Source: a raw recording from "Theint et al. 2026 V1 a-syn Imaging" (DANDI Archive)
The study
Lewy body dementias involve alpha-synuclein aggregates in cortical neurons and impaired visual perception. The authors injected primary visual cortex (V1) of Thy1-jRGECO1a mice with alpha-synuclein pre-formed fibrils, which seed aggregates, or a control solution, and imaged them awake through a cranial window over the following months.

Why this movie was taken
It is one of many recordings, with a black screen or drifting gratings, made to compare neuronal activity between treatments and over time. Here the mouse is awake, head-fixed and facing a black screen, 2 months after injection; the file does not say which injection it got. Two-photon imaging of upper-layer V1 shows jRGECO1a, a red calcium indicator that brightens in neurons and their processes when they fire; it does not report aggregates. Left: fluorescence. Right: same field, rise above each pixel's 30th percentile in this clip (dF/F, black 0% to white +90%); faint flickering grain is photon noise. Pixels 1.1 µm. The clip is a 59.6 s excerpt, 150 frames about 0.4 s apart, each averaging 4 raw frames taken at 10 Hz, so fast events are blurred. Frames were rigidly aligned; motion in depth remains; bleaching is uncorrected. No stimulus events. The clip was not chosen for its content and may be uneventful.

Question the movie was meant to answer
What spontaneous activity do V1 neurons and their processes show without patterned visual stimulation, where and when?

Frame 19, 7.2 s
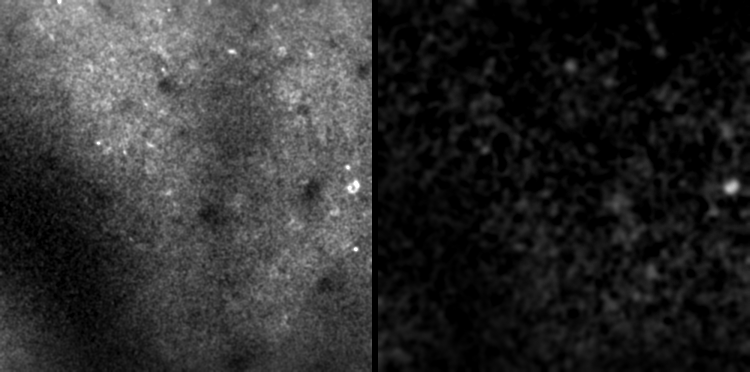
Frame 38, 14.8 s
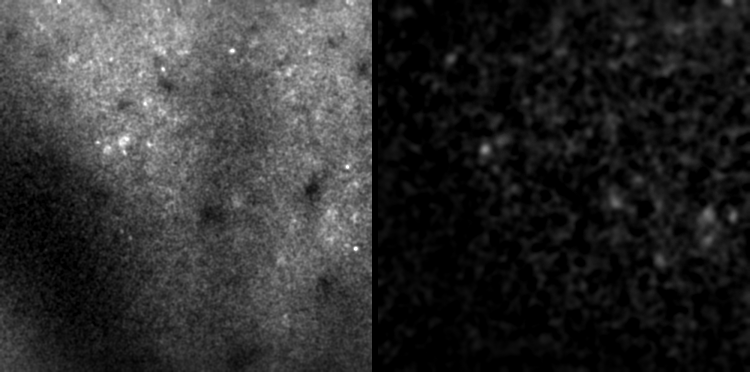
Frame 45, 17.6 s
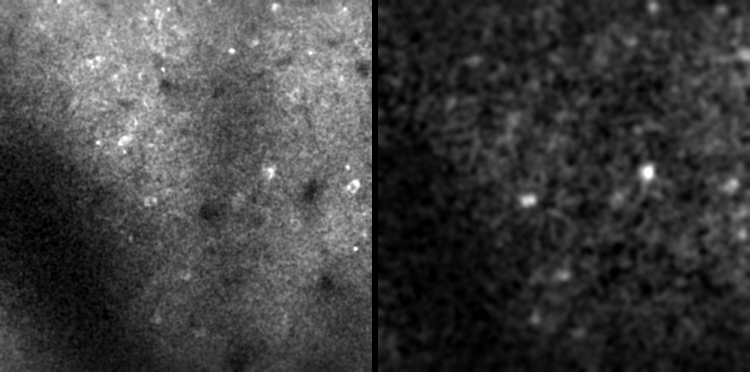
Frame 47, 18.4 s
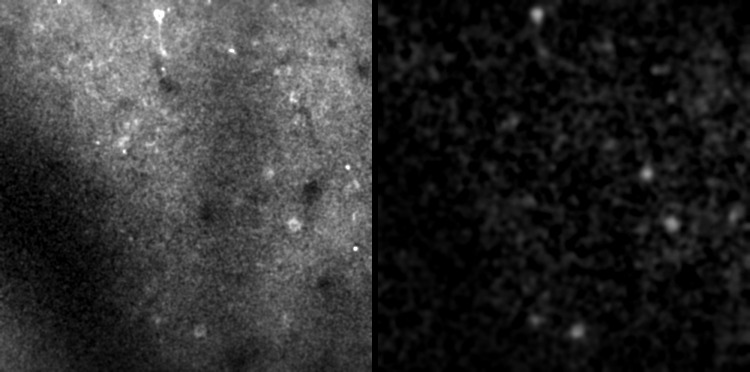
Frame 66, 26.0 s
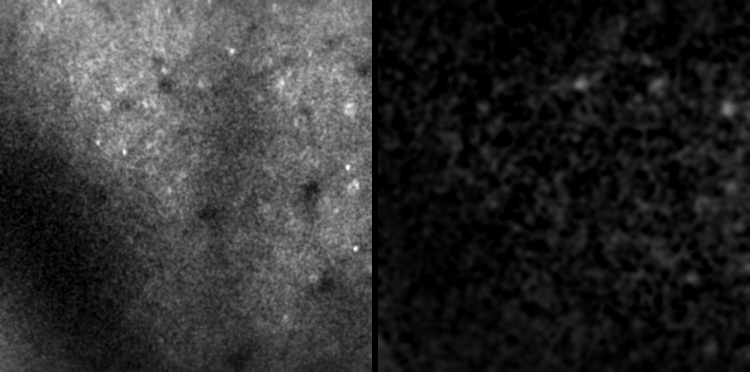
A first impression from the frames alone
The same mid-field neuron takes part in every group activation singled out in the clip. Seen: one position brightens weakly at 6.8 s, passes the ceiling at 17.6 s (residual at 18.4 s), rises modestly at 34.8 s, strongly at 47.6 s and again at 55.6 s with a trace at 56.0 s. These last four times are the group or mesh events named in the summary. In sampled frames dominated by single cells (20.4, 32.0 and 54.8 s) it is dark. The depth reference differs between events (resting-bright cluster in section at 17.6 and 34.8 s, only partly visible at 55.6 s), so one focus state does not explain it. Known: other cortical work describes neurons strongly coupled to population rate ('choristers'). Inference: this cell may be unusually well connected to the shared input. The notes did not link its 34.8 s response to the others.

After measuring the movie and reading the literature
One neuron fires with a distant partner
A brain cell that seemed to join every burst of group activity does light up at the named moments, but it joins only 3 of the 6 largest group events and is linked most reliably to one distant cell rather than to the whole crowd.

The first reader saw one neuron light up at each group event and suggested that it is unusually well connected to shared input. Against that: the neuron joins only 3 of the 6 largest group moments, or 2 of 5 by a stricter cut. The asked-for 10 Hz test cannot be run on this clip, behaviour is not recorded in it, and coupling under gratings is not significant (p 0.10).

The brightening itself is real. At 6.8, 17.6, 34.8, 47.6 and 55.6 s a cell body at one position rises by 30-104%, and its surroundings by 1-25%. The responses at 6.8 and 34.8 s are weak. Two of the named 'group events', 17.6 and 47.6 s, had ordinary numbers of other active cells. The neuron also fires at 38.4 s, between the frames the reader saw, when few others were active.

Does it follow the crowd? Thresholded traces say so (r 0.24-0.31), but 16-27 cells pass the same tests, and unthresholded traces do not agree. Removing its closest partners weakens the effect or removes it, depending on the metric. Modest coupling is not excluded.

The narrower pattern is a pair. A cell about 138 um away joins 4 of the neuron's 7 onsets, and the neuron joins 4 of that cell's 5. It is the best of 85 possible partners in each half of the clip, and again under gratings (r 0.38, family-wise p 0.014), though transients there are small. Its correlation of 0.64 passes a search over all 3599 pairs at 5% but not at 1%. A third cell, 205 um away, joins 5 of 7 onsets but fails that search and does not repeat under gratings. Without the seven events no correlation remains, so everything rests on few events.

Could processing have made this? Averaging four raw frames merges firing within 0.4 s, so 'together' means only that; order is lost. Rigid alignment leaves depth motion, and 6.8, 34.8 and 55.6 s are poorly focused frames, but regressing brightness and focus leaves the pair link intact. A 60 s excerpt can make a pair look special: two other half-clip partners failed in the other half.

Small co-active groups in awake mouse visual cortex are known (PMC8376248), and partnered cells occur in all five clips measured. The source paper could not be opened, and this mouse's treatment is unknown. What is seen is coincident firing in one pair, two clips of one mouse. Cause, wiring, cell type and any link to alpha-synuclein are untested. I put about 65% on an ordinary small group rather than a hub cell.

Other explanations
1) Chorister coupled to the population rate (about 15%). For: thresholded activity gives r 0.24-0.31, p 0.007-0.014, rank 3-6; seven onsets meet higher counts, p 0.013. Against: 16-27 cells pass p<0.05 on the same measures; unthresholded coupling among robust cells is r 0.06, p 0.26; outside the named windows -0.13, rank 77 of 86. Onset test without frames 18 and 140 p 0.14, without two partners p 0.087, with both removals p 0.49. But frames 18 and 140 are hand-removed, and omitting only the two partners still leaves p 0.047 for five onsets, so a modest coupling is not excluded.
2) Chance plus choosing events and cell by eye (about 15%). For: all-pairs significance only at 5%; seven events. Against: two all-four members in 0 of 5000 shuffles, any member in 1.6% (does not correct for the picked frames); split halves and gratings agree for one partner.
3) Depth motion or shared brightening (about 5%). For: frames 18, 88 and 140 are in the lowest 8% of focus; frame 140 is 17% brighter overall and 15% brighter in the dark area. Against: frames 45, 97 and 120 are not extreme; pair links survive regression; non-cell points reach at most r 0.25 with the target.
4) Running, whisking or arousal driving a subset: compatible with the main explanation, cannot be tested because the clip has no behaviour.

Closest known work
Nearest, opened: PMC8376248, layer 2/3 ensembles in awake mouse visual cortex, spontaneous and evoked, tested by circular shifts. Same: small groups repeatedly co-active without patterned stimulus. Differs: GCaMP, six mice, weeks of tracking. Left as new: only this individual pair in one 60 s jRGECO1a clip.
PMC6557841 (opened): awake mouse V1 pyramidal cells range from soloists to choristers. Differs: group statistics; this cell is not a robust chorister.
PMC7224697 (opened): population coupling from two-photon imaging of mouse visual cortex, related to plasticity. Differs: visual stimulation, no event roster for one cell.
PMC8643497 (opened): fibril-seeded mice, pairwise correlations unchanged when stationary, raised during whisking. Differs: somatosensory cortex, 9 months, group comparison.
PMC13171287 (abstract only): choristers and soloists in macaque V1/V4.

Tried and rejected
- A trio claim: narrowed to one pair, because the second partner fails the all-pairs threshold and the gratings.
- Population coupling over two cell sets, six trace definitions and three exclusions: metric-dependent. Leaving out five partners gives r -0.18 to 0.06 (p 0.23-0.99) in 86 cells and -0.08 to 0.15 (p 0.05-0.81) in 135; the five are partly chosen by correlation, so this is harsh. Leaving out two gives -0.07 to 0.18 (p 0.05-0.76) in 86 cells.
- Positive control: a synthetic cell firing on the six fullest frames is found (r 0.36, p 0.007); it shows sensitivity to strong coupling only.
- A count over all 135 positions made 18.4, 34.8 and 55.6 s look like top events; 86 robust cells showed missed ones.
- A bond with x254,y43 dropped: r 0.35, below the 0.44 family-wise level, 0.04 outside the named events.
- Not possible: the 10 Hz test and the full 300 s recording (only 0.4 s averages of a 60 s excerpt), tracking at 1 month (other field). The fifth movie, another mouse under gratings, was not opened. The first script failed on an import.

